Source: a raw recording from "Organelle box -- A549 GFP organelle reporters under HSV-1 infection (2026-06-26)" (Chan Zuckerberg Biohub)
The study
Live A549 human lung adenocarcinoma cells, each well carrying one GFP-tagged organelle marker (NPM1, H2BC21, SLC3A2, ACTB, G3BP1 or CLTA), were left uninfected or infected with mCherry-tagged herpes simplex virus 1 (HSV-1) at MOI 3 and imaged by spinning-disk confocal.

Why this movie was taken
It is one of 32 infected fields (wells B6, C6) filmed with the CLTA marker, alongside 9 uninfected fields (well A6); it was not chosen for what it shows. Top left: GFP-tagged CLTA, marking clathrin-coated vesicles (maximum projection, which may not span the whole cell depth). Top right: label-free phase reconstructed from brightfield, one plane. Bottom left: viral mCherry, which fills infected cells, one plane. Bottom right: Hoechst (DNA), one plane. Seven frames at 0, 3, 6, 9, 12, 15 and 18 h after virus addition; 0.352 µm per pixel at source. Fluorescence is reduced in size, with gamma 0.7 and fixed contrast; the brightest parts can saturate. There is no correction for bleaching, drift or focus. Cells can move, divide or detach unseen between frames, and fields of one well may overlap.

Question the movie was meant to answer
Do the clathrin reporter, cell shape, nuclei and viral mCherry signal change over 18 h after virus addition, and if so when and in which cells?

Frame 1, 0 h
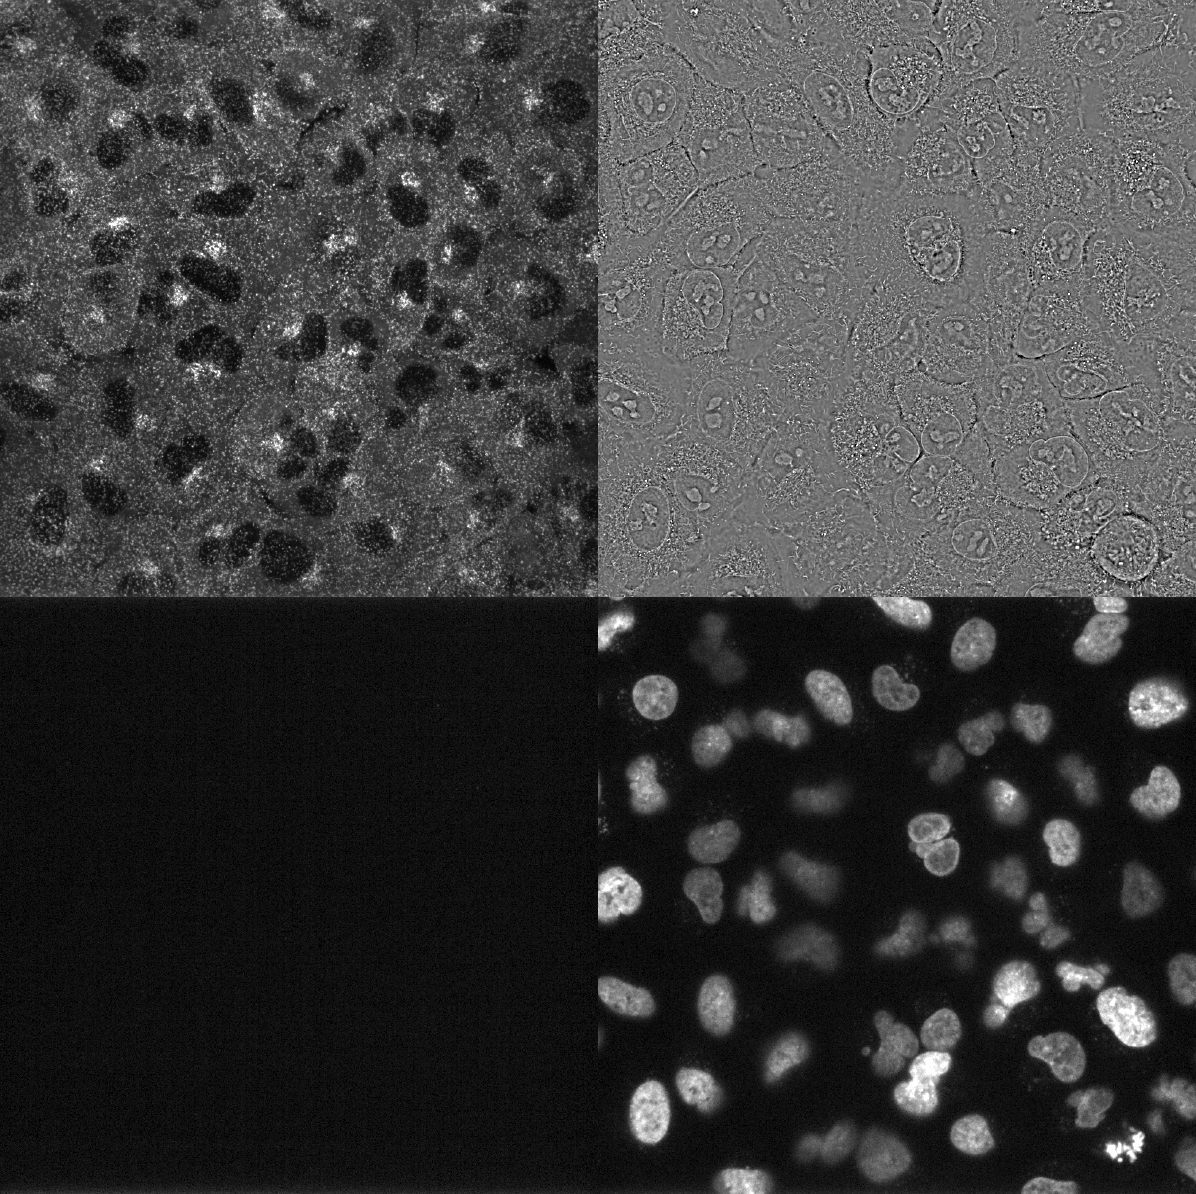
These A549 cells form a confluent epithelial sheet with membrane traffic running at rest. CLTA is a clathrin light chain: with the heavy chains it builds the lattices that bud vesicles from the plasma membrane during endocytosis and from the trans-Golgi network (TGN) and endosomes during sorting. Both pools are visible, as fine puncta scattered across each cell and a dense cluster beside many nuclei, probably TGN and recycling endosomes. The diffuse haze is probably unassembled cytosolic clathrin plus out-of-focus coats, and it is largely excluded from nuclei.

HSV-1 delivers its DNA to the nucleus, transcribes and replicates there, and later relies on TGN and endosomal membranes for envelopment. The experiment therefore asks whether infection reorganises the clathrin pools, cell shape and chromatin. At MOI 3, Poisson statistics predict that about 95% of cells receive infectious virus, though expression need not be synchronous.

No viral mCherry is detectable yet, as expected before viral gene expression; this does not show which cells virus has entered. The cells are spread and closely apposed, with prominent nucleoli. Many nuclei are lobed or fragmented-looking, a pre-existing irregularity that should not later be blamed on virus. One rounded cell has condensed, irregularly arranged chromosomes and is in mitosis, so the population is still cycling.

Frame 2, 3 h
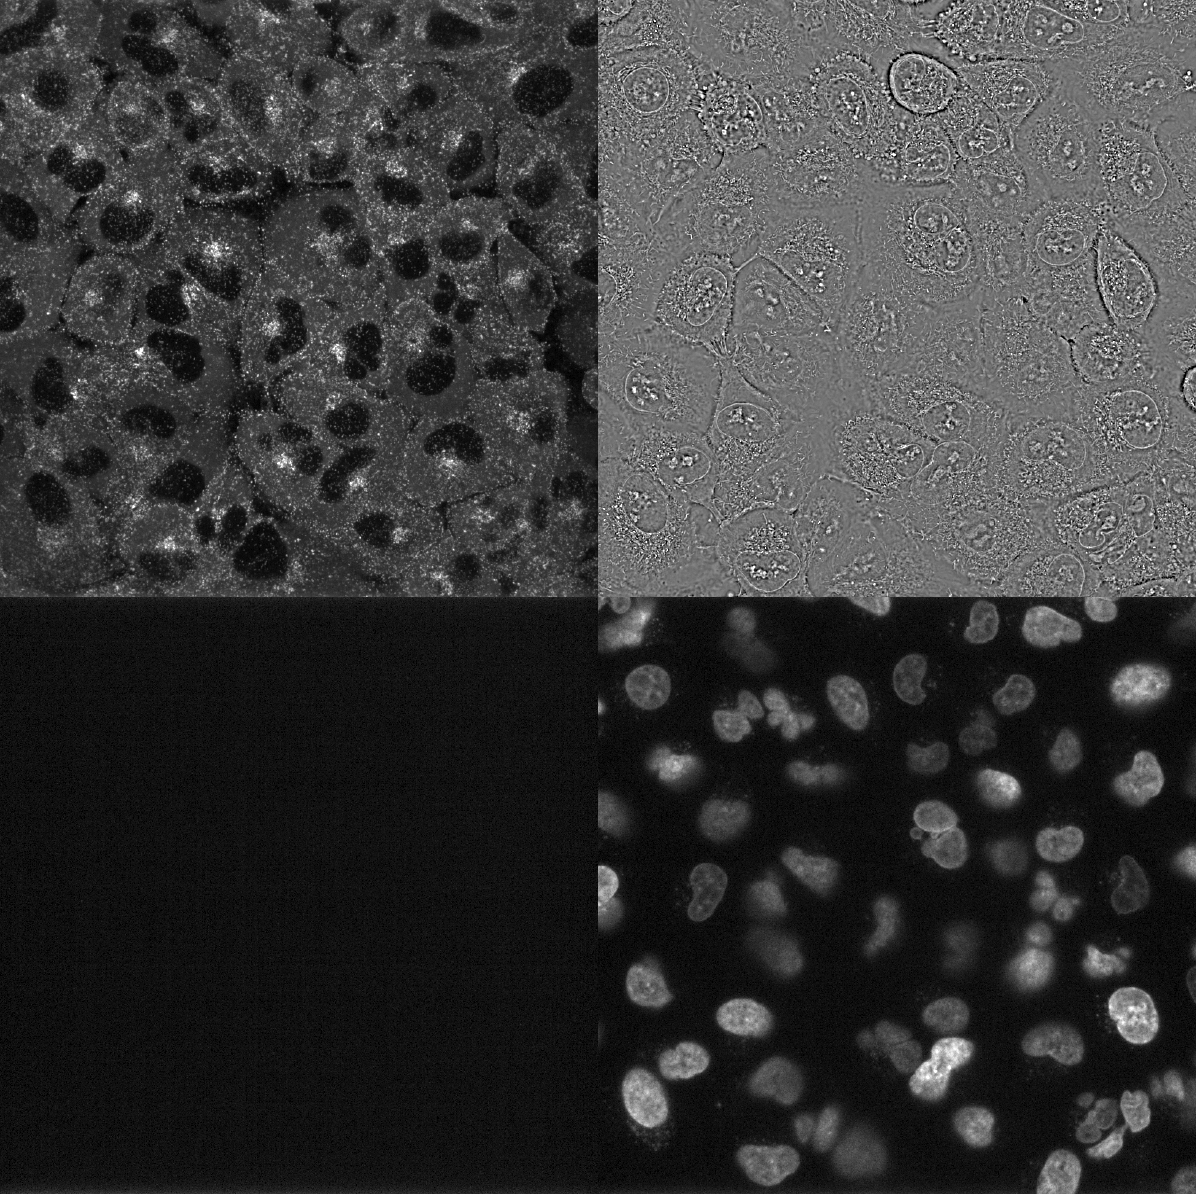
Infection is still silent by the mCherry readout at 3 h, though cells may already be making immediate-early viral proteins that this reporter does not show. The monolayer is loosening very slightly: dark clefts in CLTA, about 1% of the field, now separate some neighbours, and a few cells have drawn in to rounded or spindle outlines around intact interphase nuclei. This could be early virus-induced retraction, normal motility or a response to inoculation; uninfected fields also shift over these three hours, some closing gaps and one opening them, so the change is not yet distinctive of virus.

Clathrin sorting looks broadly intact, since juxtanuclear CLTA clusters persist in many cells. Scattered puncta are slightly sparser, over a smooth cytosolic haze. Uninfected fields lose a similar share of their puncta over the same interval, so this is not evidence that virus has reduced coated pits; medium change, imaging or captured cell depth could account for it.

The mitotic cell has probably divided: its condensed chromosomes and rounded outline are gone, and flat cells with small, irregular interphase nuclei occupy that area. Elsewhere, nuclei and nucleoli show no consistent viral remodelling, and lobed nuclei remain common, as before.

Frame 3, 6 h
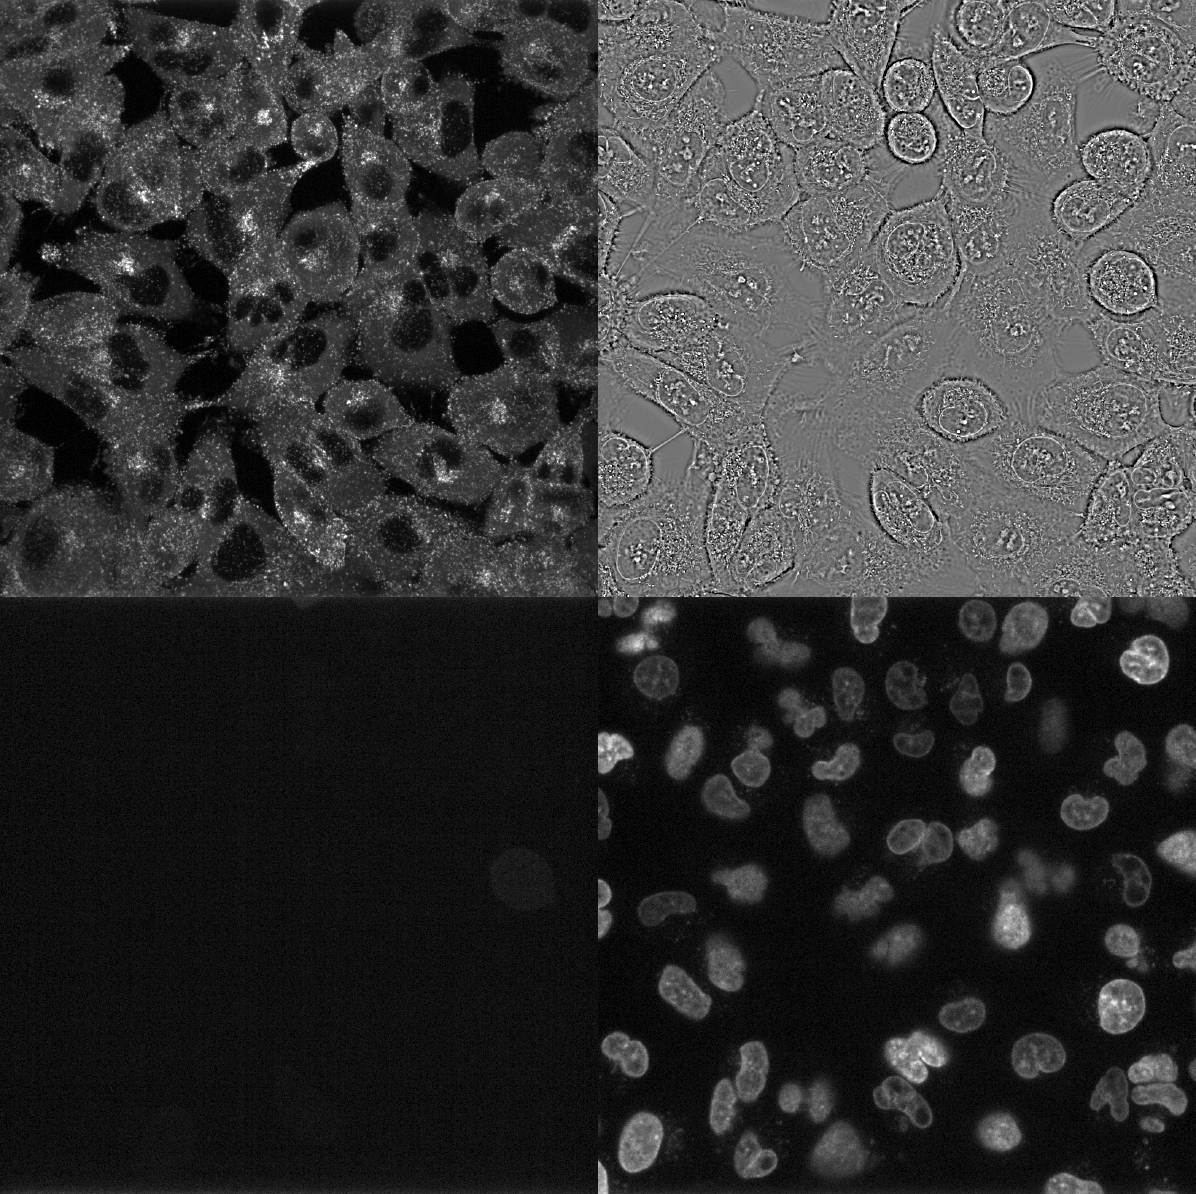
Infection becomes visible at 6 h, asynchronously. One whole cell clearly shows faint viral mCherry, part of another is at least as bright at the field edge, and two more, including a drawn-in spindle cell, sit barely above background. The clearly positive cell is rounded and lies where a spindle-shaped cell stood at 3 h, probably the same cell. Its nucleus has a bright Hoechst rim around a dim interior, consistent with viral replication compartments displacing host chromatin, though no viral DNA marker confirms this.

The whole sheet has now retracted: cell-free gaps have opened across about a tenth of the field, thin retraction fibres span some of them, and many more cells are rounded around interphase nuclei. Most lack mCherry, so the contraction probably reflects early viral effects on adhesion and cytoskeleton that precede detectable reporter. Uninfected fields close their gaps over the same hours, which argues against a general culture effect. A few mCherry-negative nuclei also look thin-rimmed and pale inside, but focus could contribute.

CLTA puncta and juxtanuclear clusters persist, including in retracted cells, so clathrin organisation has not collapsed, and the sparser puncta at 3 h look less like progressive coat loss.

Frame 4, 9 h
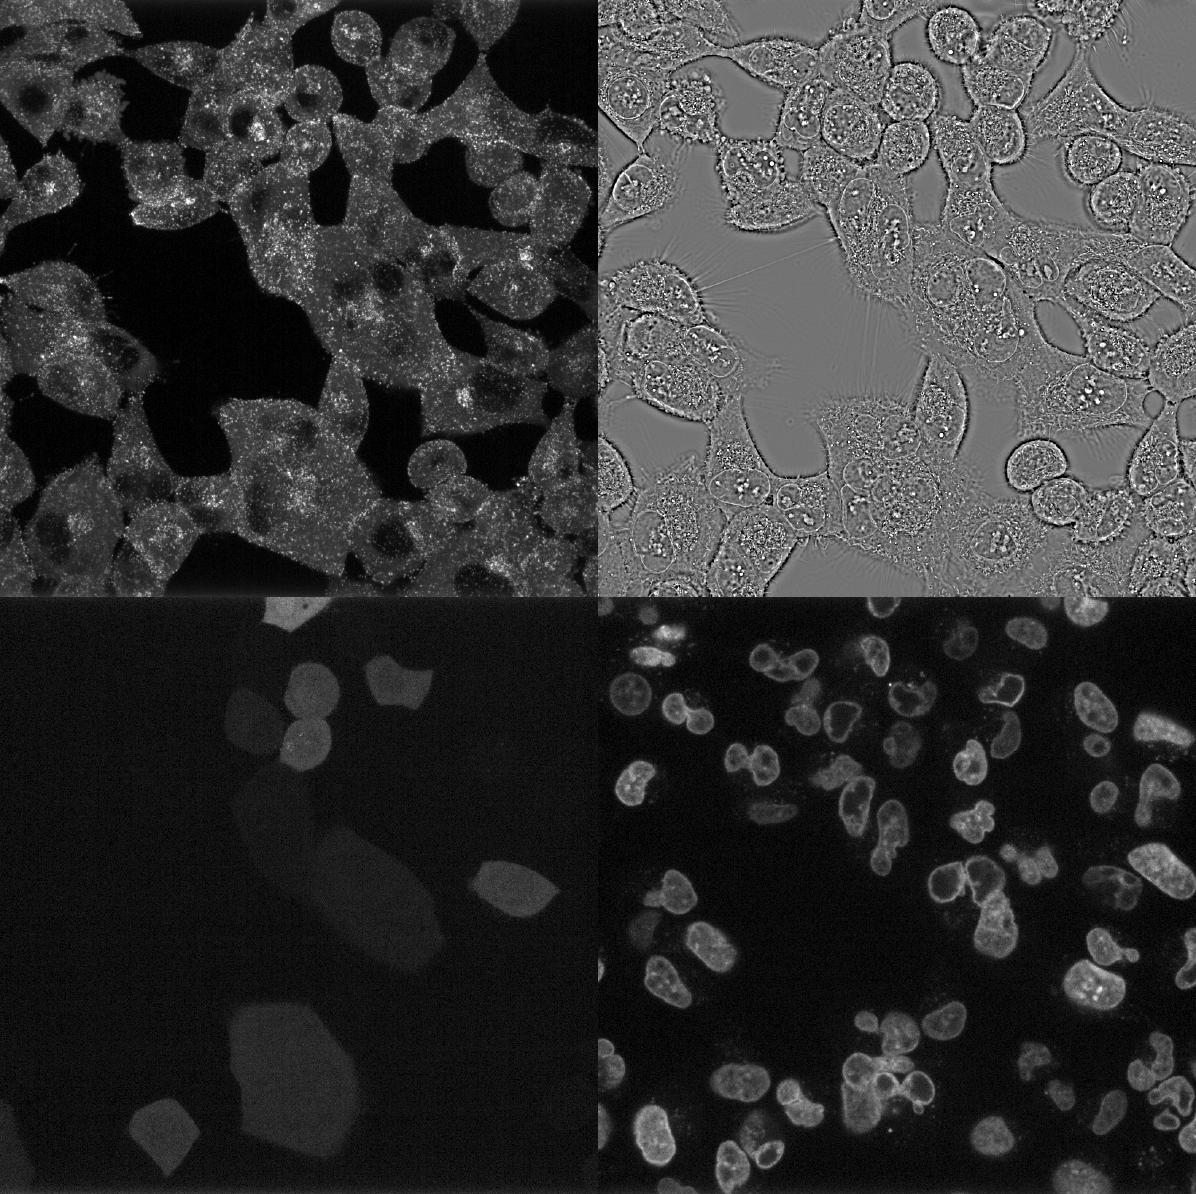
Viral expression is spreading, and infected cells now appear to be fusing. About ten mCherry-positive areas are visible. The cell that was positive at 6 h is brighter and now elongated rather than round. Two cells already rounded but mCherry-negative at 6 h now express it, which supports the idea that rounding precedes detectable reporter.

Two large areas are evenly filled with mCherry and enclose several clustered nuclei with no internal border. At 6 h each area held cells with visible limits. In the lower one, a faintly mCherry-positive spindle cell stood sharply outlined against an mCherry-negative neighbour; its outline is gone and about six nuclei share one cytoplasm. In the upper one, a rounded binucleate cell stood beside a separate flat cell; now two thin-rimmed nuclei and one still evenly filled nucleus lie together. Probably viral fusion glycoproteins merged infected cells with less advanced neighbours, although tight overlap is not fully excluded. A fainter cell borders the upper one but remains distinct.

Thin chromatin rims around dim interiors, consistent with expanding replication compartments, mark most mCherry-positive nuclei but only about a fifth of the others. The sheet has contracted into islands, leaving over a quarter of the field bare. CLTA puncta persist, and in both fused areas a loose cluster lies among the nuclei.

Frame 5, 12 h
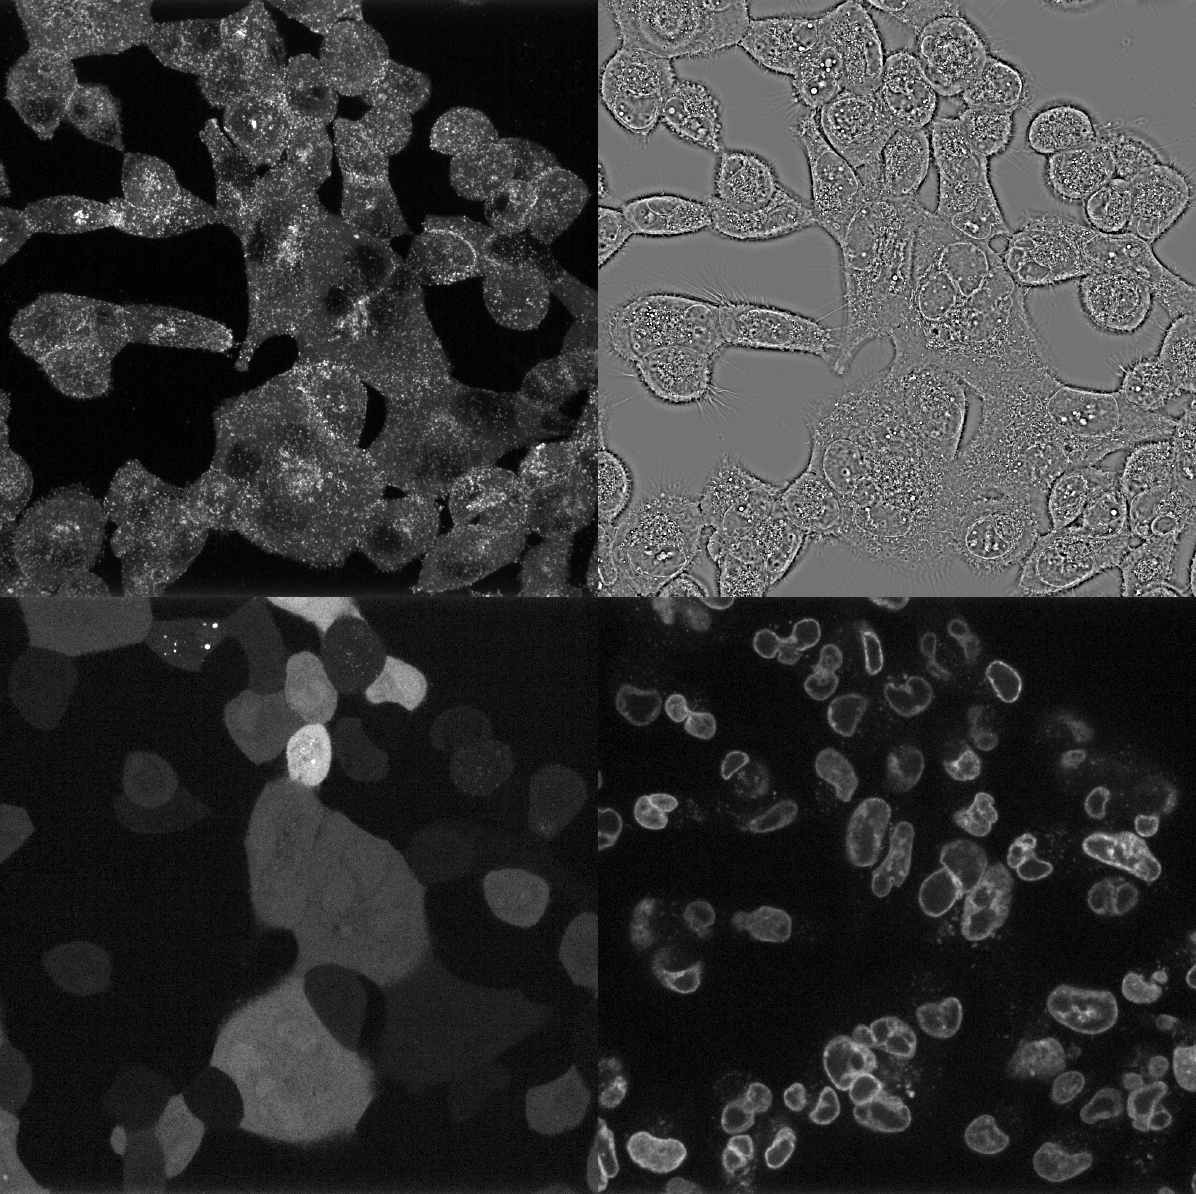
Viral expression becomes widespread. Most cells carry mCherry, many still faintly, so later-expressing cells are catching up while early ones brighten; one of the two rounded cells that lit up by 9 h is now among the brightest. A few cells also contain mCherry puncta, perhaps reporter aggregates, viral assemblies or endolysosomal material.

The upper multinucleate cell and the fainter strip beside it at 9 h now match in mCherry level. A match alone does not prove fusion: a thin dark crease still runs along part of their contact, so they may simply have reached the same level as separate cells. The lower multinucleate cell has brightened and rounded, while a dimmer cell nestled against it keeps a sharp boundary, so contact alone has not merged them.

Thin chromatin rims now mark about half the measured nuclei, consistent with expanding replication compartments, and they are commoner in mCherry-positive cells. CLTA puncta persist, and the multinucleate cells retain prominent clusters near their grouped nuclei, so clathrin-bearing sorting membranes have not dispersed there. Outside them, the remaining sheet keeps breaking into rounded clumps, though cell-free area grows only from about 28% to 32% of the field, so contraction is slowing.

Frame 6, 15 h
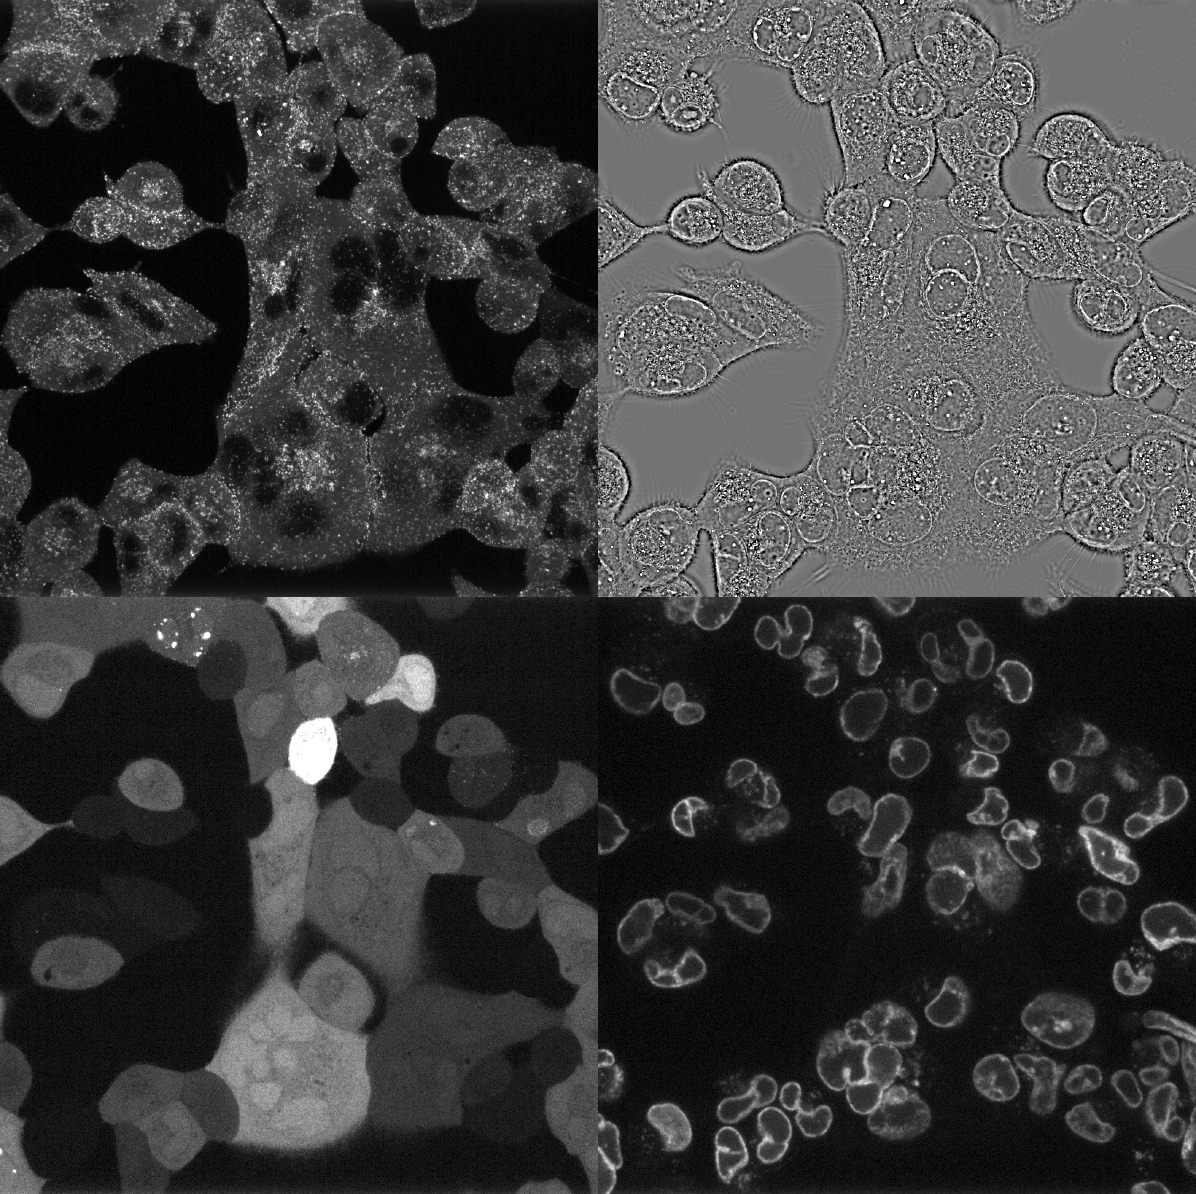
Viral expression keeps rising almost everywhere, and fusion remains selective. The strip and the large upper cell that matched in mCherry at 12 h now differ almost twofold across a sharp border, so their cytoplasms have not mixed. Fusion looks likely at the top edge, where three areas of distinct mCherry level at 12 h now share one level without visible borders, while bright puncta stay localised, as expected if soluble reporter equilibrates but larger aggregates or compartments do not. Only one of the three was brighter at 12 h; the other two already matched each other.

The lower multinucleate cell brightens, with mCherry enriched in several nuclei. The cell nestled against it has also brightened strongly yet stays separate, and a line of CLTA puncta marks the larger cell's border with its dim multinucleate neighbour.

Thin Hoechst rims become the majority state, in over four-fifths of measured nuclei, consistent with growing replication compartments. CLTA puncta and clusters persist. The sheet has stopped opening further, and contraction is not uniform: part of one isolated island has spread again, and its flattened area is only faintly mCherry-positive.

